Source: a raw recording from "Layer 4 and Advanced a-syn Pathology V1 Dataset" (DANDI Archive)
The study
Alpha-synuclein preformed fibrils, which seed Lewy-like aggregates, were injected into mouse primary visual cortex (V1). Neuronal calcium was then imaged in vivo, in layer 4 (Scnn1a-Cre:GCaMP8s mice, 3-6 months later) and at an advanced stage (Thy1-jRGECO1a mice, 11-13 months).

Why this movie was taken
It is one of many recordings collected to follow cortical activity, not chosen for what it shows, and may be uneventful. It is a spontaneous run (no stimulus listed) in live Thy1-jRGECO1a mouse 1222, 11 months after injection; fibrils or control is not stated. Two-photon imaging at 10 Hz of jRGECO1a, a red calcium indicator in excitatory neurons that brightens when they fire; it does not label aggregates. Left: fluorescence, fixed contrast. Right: same field, dF/F above each pixel's 30th percentile in this clip, 0% (black) to +52% (white); fine speckle is noise, embossed edges are tissue motion. The clip runs 0-59.6 s: 150 frames, 0.4 s apart, each averaging 4 raw frames (459-1058 of 3000), then smoothed in time and space, so brief events are blurred. Frames were rigidly aligned (largest shift 7 px); bleaching is uncorrected. Scale and depth not given; orientation may be rotated or mirrored.

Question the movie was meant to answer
Does fluorescence in this V1 field change during a spontaneous run and, if so, where, when, and is it distinguishable from noise or motion?

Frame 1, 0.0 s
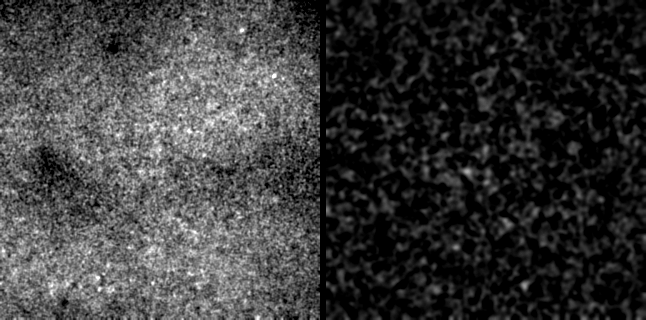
Excitatory neurons in the visual cortex of a living mouse fill this field, their cell bodies embedded in neuropil, the dense mesh of dendrites and axons through which they talk. When such a neuron fires, voltage-gated channels admit calcium, which binds jRGECO1a and brightens it. In visual cortex of other Thy1-jRGECO1a mice the signal halves within about 110-180 ms of a response peak (PMC6181368), so single spikes would be blurred here and bursts or shared activity should survive best. Even without a stimulus, cortex is normally active, as recurrent and thalamic input and changes in arousal drive sparse firing and occasional synchronous waves. Alpha-synuclein aggregates could disturb this by impairing synapses or killing cells, but this animal's treatment is unknown and aggregates are unlabelled.

At the start the network looks quiet. Baseline jRGECO1a forms a diffuse haze, mostly neuropil, with few cell bodies resolved; the dark patches are probably blood vessels or their shadows. The tiny steady-looking bright points could be indicator trapped in lysosomes, where jRGECO1a accumulates in these mice (PMC6181368), or age-related lipofuscin. In dF/F, faint speckle covers the field, and the few brighter spots near the centre are too small and weak to call firing neurons unless they persist or recur.

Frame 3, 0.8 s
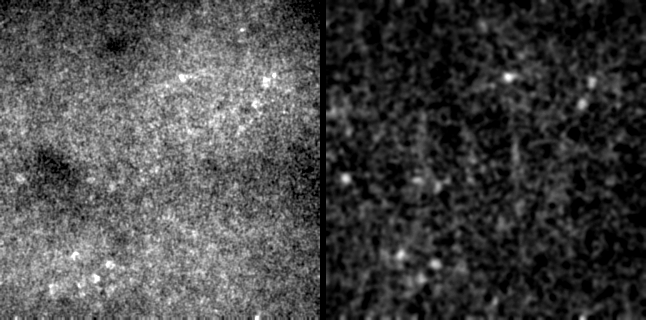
A scattered group of neurons has probably just fired within the same second. At 0.4 s, only a cell beside the large vessel-like shadow is clearly rising in dF/F. By 0.8 s it is much brighter and has been joined by a cluster on the same side of the field, a pair at the opposite side and one cell near the upper middle. That last cell also shows thin processes running from its bright centre, probably dendrites filling with calcium as spikes spread back into them.

Most of the surrounding neuropil changes little, so this looks like sparse co-activation, perhaps from shared recurrent input or a change in arousal, not a field-wide wave. The spots are compact, far above the speckle and without embossed edges, which argues against sideways motion. A small focus shift could still reveal cells, and a decay over the next second or so would favour firing. The weak central spots at 0.0 s did not persist, so they were probably noise.

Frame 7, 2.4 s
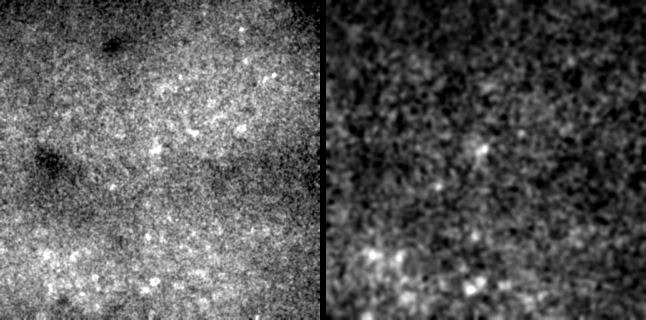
Activity passes from the first group of neurons to a largely different set, which probably means successive firing within the network, although a change of focus could contribute. The cell beside the vessel-like shadow and the pair on the opposite side lose their dF/F signal by 1.6 s, the decay expected as calcium is pumped out and unbinds from jRGECO1a. The upper-middle cell fades too, while a close neighbour brightens at 1.6 s and is gone by 2.4 s. One cell in the lower cluster stays bright throughout, probably through repeated spiking.

By 2.4 s a central cell and several lower cells have switched on, and the neuropil around the lower group has brightened. This suggests broader local synaptic and dendritic activity than at 0.8 s. Some tiny bright points stay put, which argues against a large shift in depth. However, the vessel-like shadows change outline slightly as the visible cells turn over, so some neurons may have moved into or out of the focal plane.

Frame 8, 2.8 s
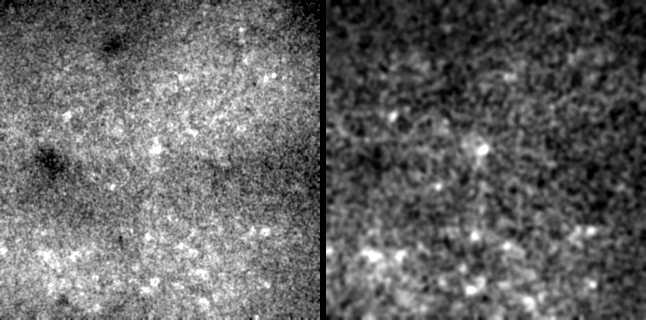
The network is now recruiting neurons faster than it loses them, so activity is building into a broader co-active episode. The central cell and the pair in the lower cluster keep or gain jRGECO1a signal, while several neurons join them within 0.4 s: some scattered across the lower field on the side away from that pair, and one isolated cell beyond the larger vessel-like shadow. Neuropil between the lower cells also brightens in patches, as expected if their dendrites and local axons are active together.

Shared synaptic input, from recurrent connections or a change in arousal, could raise many cells at once, but a spreading direction cannot be resolved at this frame interval. The central cell has a short extension, probably a proximal dendrite carrying calcium; the fainter trail beyond it is too close to noise to trace. The vessel-like shadows barely change, so this latest recruitment is harder to blame on a focus shift than the earlier turnover.

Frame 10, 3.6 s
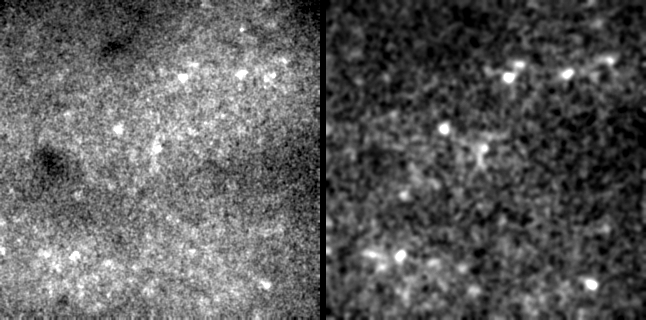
The broad episode peaks at 3.2 s and then begins to wane, as activity shifts to a sparser, brighter set of neurons. A cell near the central neuron and a pair in the upper field switch on by 3.2 s; one of the pair lies where the upper-middle cell fired at 0.8 s, so that neuron has probably fired again. Two more upper neurons become clear by 3.6 s, while an isolated cell at the lower edge strengthens throughout. Meanwhile most of the scattered lower cells fade, and neuropil dims with them, as expected if shared input is waning and calcium is being cleared. One cell of the lower pair keeps its jRGECO1a signal, probably by repeated spiking.

The central neuron's process brightens by 3.2 s and remains visible, apparently branched, as its cell body dims by 3.6 s. This fits a dendrite that filled with calcium during spiking, but a slight focus shift could also favour the process over the cell body. The vessel-like shadows again change slightly, so some of the turnover may reflect movement in depth.

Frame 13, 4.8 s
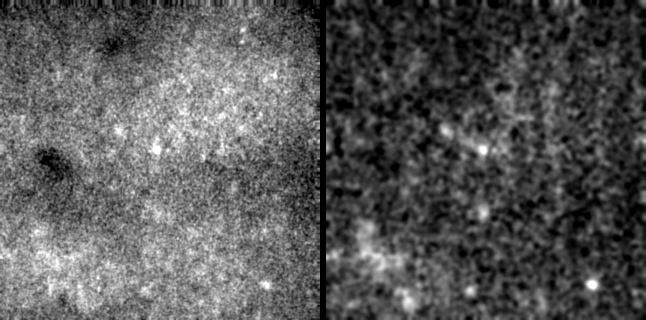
The co-active set breaks up, but tissue movement probably exaggerates how fast. The four upper neurons are still bright at 4.0 s, then vanish almost together by 4.4 s. Clearance alone could do this if they stopped firing together, because jRGECO1a in these mice can lose half its signal in under 200 ms (PMC6181368). However, the loss coincides with the start of the largest sideways displacement of tissue so far, marked by streaked frame edges, and the standing bright points in the lower cluster lose contrast, so a focus shift probably contributes.

The lower-edge cell stays bright throughout, so the loss is not a uniform dimming; it probably keeps spiking. The central cell body regains signal by 4.4 s while its neighbour fades. A thin process spans the gap between them, probably a dendrite, though this does not show they are connected. The remaining lower-pair cell fades as a diffuse patch nearby brightens, which could be neuropil activity or neuropil newly in focus.

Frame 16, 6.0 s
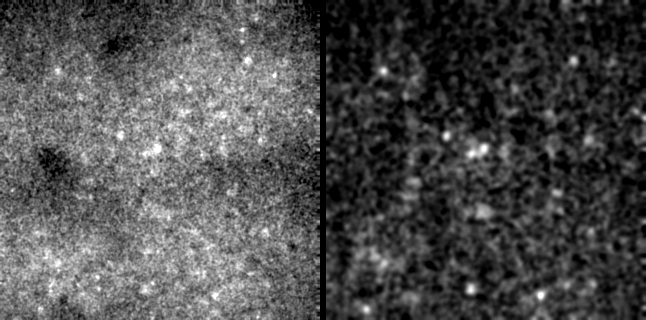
Local activity in the lower cluster winds down over about a second, while the compact sources change in a way that looks partly like a depth shift. The diffuse neuropil patch shrinks to a few brighter spots by 5.6 s and is weak by 6.0 s, and the lower-edge cell fades stepwise until it is gone. These declines are slower than jRGECO1a clearance, so they probably follow spiking that tapers off instead of stopping at once.

The central source stays bright throughout, probably by repeated firing, although the process beside it is lost by 5.2 s. At 6.0 s a spot touching it, its earlier neighbour, two upper spots and several lower ones stand out nearly together, some only hinted at 5.6 s. Shared input could recruit them, but this is also when the streaked frame edges that began at 4.4 s clear, so the tissue is moving back. Baseline fluorescence becomes more punctate and the larger vessel-like shadow softens at the same step, so a new focal plane is plausible.

I have called these sources cells, but without a scale some could be dendrites cut in cross-section.

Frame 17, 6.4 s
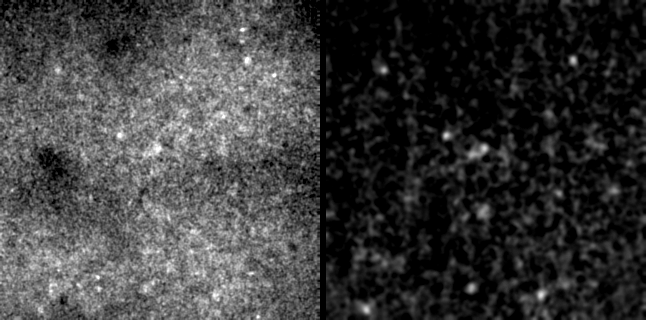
The neuropil dims across the whole field within 0.4 s, while the compact sources that stood out at 6.0 s fade but mostly stay in place. A shared drop in synaptic and dendritic activity, with calcium then clearing, could cause this, since neuropil jRGECO1a signal sums many fine processes. But dF/F falls almost everywhere, even near the vessel-like shadows, so a slight depth shift or a general loss of collected light probably contributes.

The central source and its touching partner, the spot beside them, two upper spots and several lower ones all weaken together. Because they keep their positions, this is not a fresh turnover of sources like the one at 4.4 s. The wider patch below the centre also persists; its size fits a cell body better than the small spots, which may be dendrites. The lower cluster loses its last bright points and becomes a faint haze, continuing its decline. No source clearly switches on.

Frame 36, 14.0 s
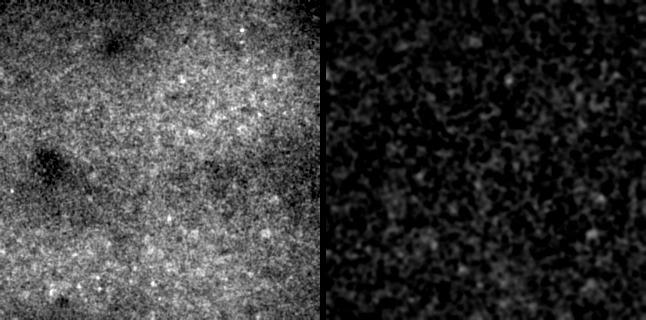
The network falls into a quieter state, with neurons or dendrites active briefly, alone or a few at a time. The central source, its partner and the upper spots are gone by 7.6 s, and the neuropil is lowest near 7 s before returning to faint speckle by 10.4 s. That fits a loss of shared input and calcium clearance, perhaps as arousal falls, although behaviour was not recorded here.

Activity does not stop entirely. At 8.4 s a compact source beside the small dark patch in the lower field peaks with a second one nearby; another at the side edge follows at 9.2 s, and most have faded by 10.4 s. The standing bright points next to the first source do not brighten with it, which favours local calcium entry over a shift in depth. At 11.6-12.0 s a bright lower-field source appears with a few others near the lower and side edges, then largely disappears by 12.8 s. Such short, staggered transients suit sparse spiking. By 14.0 s only weak spots remain, barely above noise.

Several tiny bright points and the main vessel-like shadow persist, so a large lasting focus shift is unlikely to explain the quiet.

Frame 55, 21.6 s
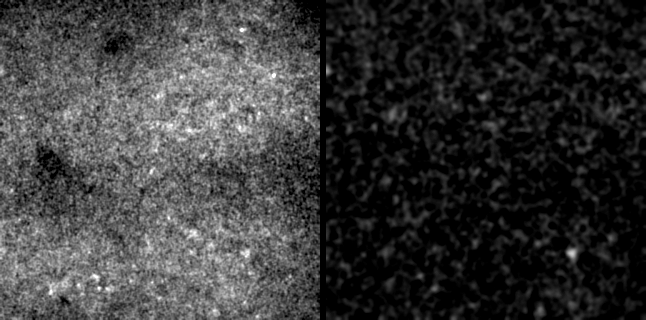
The network stays in its quiet state for another seven seconds, with neurons or dendrites firing singly or, once, as a small scattered group. A round source in the lower field is bright at 15.2 s, in the place that lit up at 11.6-12.0 s, so the same neuron or dendrite has probably fired again. It is gone by 16.4 s, when a source at the side edge is bright instead. At 18.0-18.4 s three separate sources in the lower half stand out together, perhaps through brief shared input. At 21.6 s another lower-field source brightens, close to the 15.2 s one but in a different place. Each is compact and well above the speckle, and the neuropil around it hardly brightens, so input strong enough to recruit whole neighbourhoods is probably missing.

The source beside the small dark patch at 19.2 s is less convincing, because another standing bright point nearby rises with it and slight movement could raise both. At 20.4 s the field is at its dimmest of this stretch, probably low neuropil activity or a slight loss of collected light.

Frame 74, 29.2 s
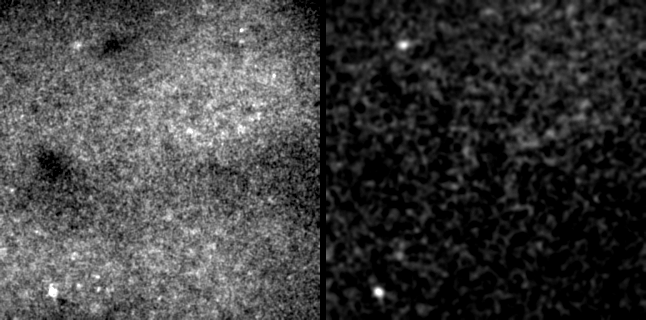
The quiet network briefly recruits two small groups in turn, then returns to isolated activity. The lower-field source seen at 21.6 s brightens by 22.8 s as a touching neighbour, another source nearby and a weaker one toward the centre join it. By 23.6 s the lower group fades, and a few upper-field sources, one of them the brightest in view, have taken over. Neuropil also rises slightly, which suggests modest shared synaptic input passing between populations. By 24.0 s the original lower source still persists, probably through renewed spiking, and a side-edge source peaks at the place that fired at 16.4 s. Most are gone by 25.6 s.

The source beside the small dark patch is then bright at 26.0-26.8 s, weaker at 28.0-28.4 s and bright again at 29.2 s. It becomes wider than the standing point it adjoins, and neighbouring standing points stay flat, so this is probably repeated bursts and not a depth shift, which would move them together. At 29.2 s a source beside the upper vessel-like shadow also switches on, and the upper neuropil brightens faintly while the lower stays dim, so this is not a field-wide wave.

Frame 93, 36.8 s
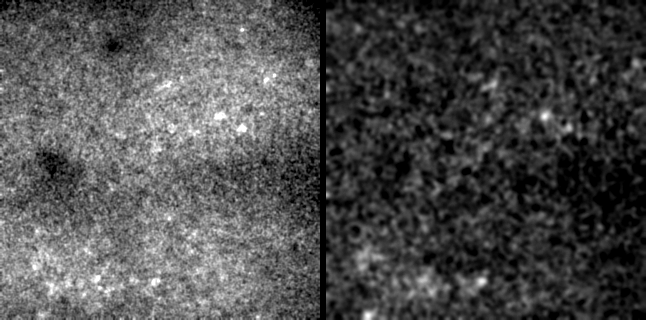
The network ends its quiet spell with a broad rise in activity, probably as shared synaptic input returns. Until about 33 s, scattered neurons or dendrites brighten briefly, mostly in the lower field and along one side, the brightest being one at the dark side band at 31.2 s; by 34.4 s almost none stand out, and 35.6 s is similar. At 36.4 s a few compact sources lead, several at places that fired at 0.8-1.6 s, so the same neurons may open both episodes. By 36.8 s the neuropil has brightened across much of the field, most strongly in lower patches that also contain compact sources, and two adjacent sources stand out in the upper field. Many dendrites and axons carrying calcium together would produce this, perhaps with rising arousal.

The rise is patchy and nearly absent in the dark band at one side, so a uniform gain in collected light cannot explain it all. However, the small dark patch in the lower field has lost contrast and the upper vessel-like shadow has shrunk, so depth movement probably contributes. The source beside that patch is still bright at 29.6-30.0 s, returns weakly at 32.0-32.8 s and fades again, in keeping with repeated bursts.

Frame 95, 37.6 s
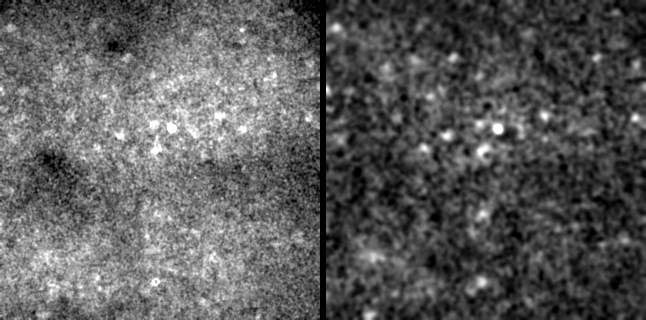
The rise in activity shifts from diffuse neuropil to a set of compact sources around the centre and upper field, probably because shared input is now driving individual neurons or dendrites to fire together. By 37.2 s a new central source and several nearby ones brighten within 0.4 s, while the adjacent pair seen at 36.8 s remains active. Among them are the central source of the first episode and one of its neighbours, so part of that earlier group has probably been recruited again. By 37.6 s the pair weakens and more scattered sources appear across the upper field. The broad lower patches fade, though several compact lower sources persist. One of these is a small ring with a dark centre, as expected of a cell body whose nucleus excludes jRGECO1a.

Speckle-level signal also fills in the previously dark side band, which could be weak neuropil activity or more collected light. Baseline fluorescence turns punctate as it did at 6.0 s, so slight tissue movement may add to the change, and returning to the same displaced plane could also reveal the same sources. The main vessel-like shadows barely shift, so a large depth change is unlikely.

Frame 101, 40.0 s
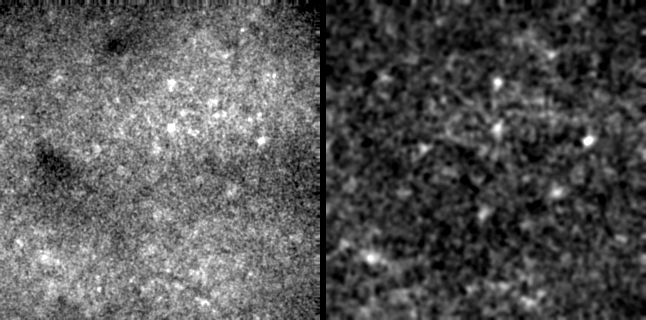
The co-active episode breaks up over about a second, as activity passes from the central group to separate neurons or dendrites, probably because shared input wanes while local firing continues. The central source fades between 38.0 and 38.8 s as its close neighbour brightens; that neighbour lasts until 39.2 s and then fades too. Most of the scattered upper sources dim by 38.8 s, as expected when spiking stops and calcium is cleared. A source toward the side edge switches on at 39.2 s and stays bright, and one near the lower edge rises with it but is weak by 40.0 s.

In the lower corner, a thin, curved streak appears by 38.4 s, and then a compact spot on it becomes brightest. This is probably a dendrite carrying calcium, perhaps attached to an active cell body.

At 40.0 s the central source returns with a new lower one, but streaked frame edges show that the tissue has just shifted, so these late gains are less certain.

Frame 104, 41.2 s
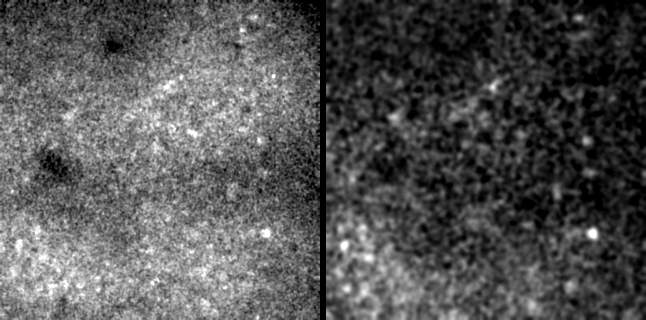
Activity moves from scattered neurons or dendrites to one lower corner of the field, probably because shared input to the first group fades as local synaptic drive rises in that corner. The central and side-edge sources stay bright at 40.4 s, which makes their signals at 40.0 s more credible. The central one then fades by 40.8 s and the side-edge one by 41.2 s, a staggered decline that suits spiking stopping at different times. The corner neuropil starts to brighten at 40.8 s, and by 41.2 s it is a broad patch with several compact sources, while one isolated source switches on abruptly on the opposite side.

The upper neuropil dims meanwhile, so a uniform gain in collected light cannot explain the pattern, but tissue tilting through the focal plane could. The corner spot on the streak is lost within 0.4 s, a top-edge source appears as abruptly, and the main vessel-like shadow sharpens. By 40.8 s the upper-middle source becomes a slanting line, probably a dendrite newly in focus or filled with calcium.

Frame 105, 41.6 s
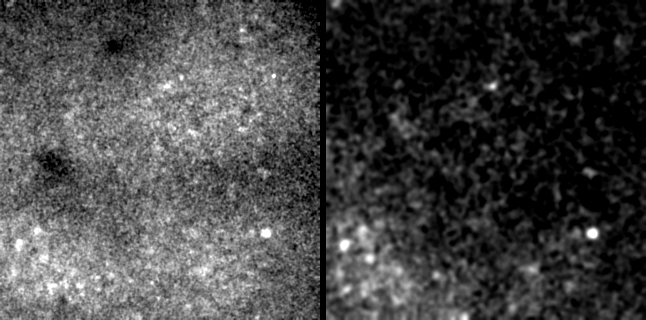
The activity becomes more sharply local. Neuropil dims across the centre and upper field within 0.4 s, while the lower corner keeps its patch of bright neuropil and compact sources. Synaptic drive has probably fallen in most of the network but persists around that corner, where the brightest sources hold their places and so are probably still spiking or slowly clearing calcium. The isolated source on the opposite side also stays bright, as renewed firing would produce. It lies where a source brightened at 2.8 and 5.6 s, so it is probably a standing member of this network and not new tissue brought in from elsewhere.

Because these sources stay bright while the surrounding dF/F falls, a general loss of collected light cannot be the whole explanation, though it could deepen the dimming. Both vessel-like shadows hardly change, which makes a large depth shift unlikely, but slight tilt remains possible. The upper-middle source keeps its bright centre but loses most of its slanting extension; a thin process also ran there at 0.8 s, so it is probably a real dendrite whose calcium signal is fading. A spot cut off by the lower edge is too incomplete to interpret.

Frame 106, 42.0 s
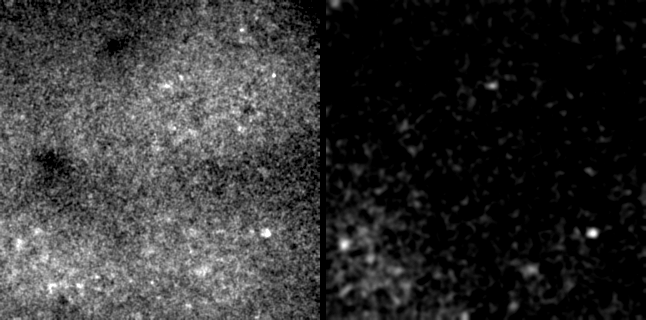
The local episode in the lower corner is now winding down along with the rest of the field, probably because synaptic drive falls there too and calcium is cleared from its dendrites and axons. The corner neuropil dims clearly within 0.4 s but still stands above its surroundings. Its compact sources fade in place at different rates: one remains bright while its neighbours weaken markedly, as expected if it is still spiking or began with more calcium.

Elsewhere, neuropil dF/F falls to or below its baseline almost everywhere, and raw fluorescence dims broadly. So general a drop could include some loss of collected light, as at 6.4 s. The isolated source on the opposite side nevertheless stays bright, and one in the lower field holds or slightly gains signal, so local activity probably outlasts the shared decline. Both vessel-like shadows stay put, giving little sign of a large focus shift.

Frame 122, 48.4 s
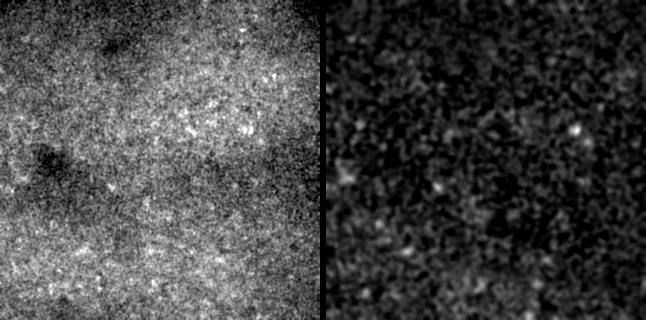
The network drops into a brief trough after the episode, then recovers unevenly, probably as shared synaptic drive lapses and returns. At 42.4-43.2 s raw fluorescence falls about a tenth below its quiet level, in the vessel-like shadows nearly as much as in neuropil, so part of this is probably lost light. In other mice, blood-volume changes alter two-photon signals during behaviour (PMC12119086). The isolated source on the opposite side still stands out; it dims at 42.8 s, brightens again to about 40% dF/F by 44.4 s, and is gone by 46.4 s. Such renewed brightening suggests a second bout of firing, and its ring shape suggests a cell body.

By 45.2 s the lower neuropil has risen, with a few compact sources, while the upper field stays dark; by 46.4 s dF/F is even speckle with almost no sources. That staged return argues against a uniform change in collected light alone, though tilt remains possible.

Sparse activity then resumes. The cell beside the larger vessel-like shadow, active at 0.8 s, is bright again at 46.8-48.0 s and weaker at 48.4 s, when several scattered sources appear. Baseline is again more punctate in the upper field, so slight depth movement may contribute.

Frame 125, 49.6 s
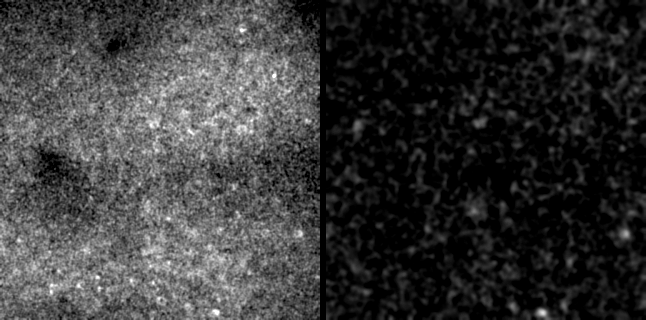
The network slips back toward a trough as its scattered activity burns out one source at a time. The source near the larger vessel-like shadow is lost by 48.8 s, while a lower-field source and one at the side edge switch on and the bright upper-field source strengthens. The lower one nearly vanishes by 49.2 s. The upper one fades over 0.8 s, in raw fluorescence too, and the side-edge one peaks at 49.2 s before weakening. These staggered times suit separate bursts followed by calcium clearance better than one shared input ending.

Neuropil dF/F falls across most of the field by 49.2 s and further by 49.6 s, probably as synaptic drive lapses again. A small diffuse patch below the centre persists, perhaps a weakly active cell body or local neuropil.

The upper vessel-like shadow sharpens and the larger one broadens as the neuropil dims, so depth movement probably contributes. The source newly bright at the lower edge at 49.6 s is therefore uncertain.

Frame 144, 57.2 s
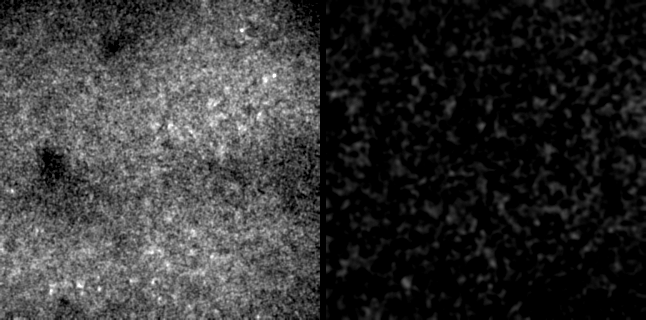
The network makes one more patchy recruitment, then settles into quiet, probably as synaptic drive returns locally and lapses again. After a near-silent field at 50.8 s, neuropil brightens by 52.0 s in two separate patches, one between the vessel-like shadows and one around the small dark patch, where compact sources also appear. From 52.4 s one lower-field source is the brightest in the field, in raw fluorescence too, and it stays bright until about 54 s. That outlasts jRGECO1a clearance, so it probably fires repeatedly. A second joins it by 53.6 s, when the lower neuropil patch has gone and the other has weakened.

By 54.8 s both have faded and scattered sources replace them. One, at the side edge, sits where the 49.6 s source did, so the same neuron or dendrite probably fired again, although a return to the same depth could also reveal it. The one beside the small dark patch lies on a standing bright point and remains doubtful.

By 56.0 s almost nothing stands out, and 57.2 s is similar. The upper shadow blurs and sharpens meanwhile, so small depth shifts may contribute.

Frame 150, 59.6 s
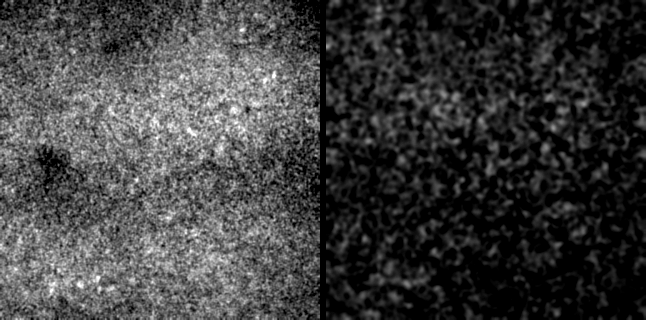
A few neurons or dendrites fire in a staggered sequence in the lower field, while weak synaptic activity probably passes from one side band to the upper neuropil. Side-band and nearby lower neuropil rises first, at 57.6-58.4 s, and fades by 59.2 s as the upper neuropil builds from 58.0 s and stays raised at 59.6 s. The lower-edge source rises by 58.0 s, peaks at 58.4 s and fades by 58.8 s. By then a source near the small dark patch and one toward the opposite side are bright; both weaken at 59.2 s and are lost by 59.6 s. The one near the patch also brightens in raw fluorescence, beside the standing bright points rather than on them, and the same place had lit up near 22 and 31 s, so it is probably a neuron that fires now and then.

The upper vessel-like shadow blurs as the upper neuropil rises, so tilt or depth movement could contribute. The coarser grain in the last frame is probably noise.

Over the minute, brief compact transients rise clearly above noise, but movement keeps many from being firmly assigned to spiking.

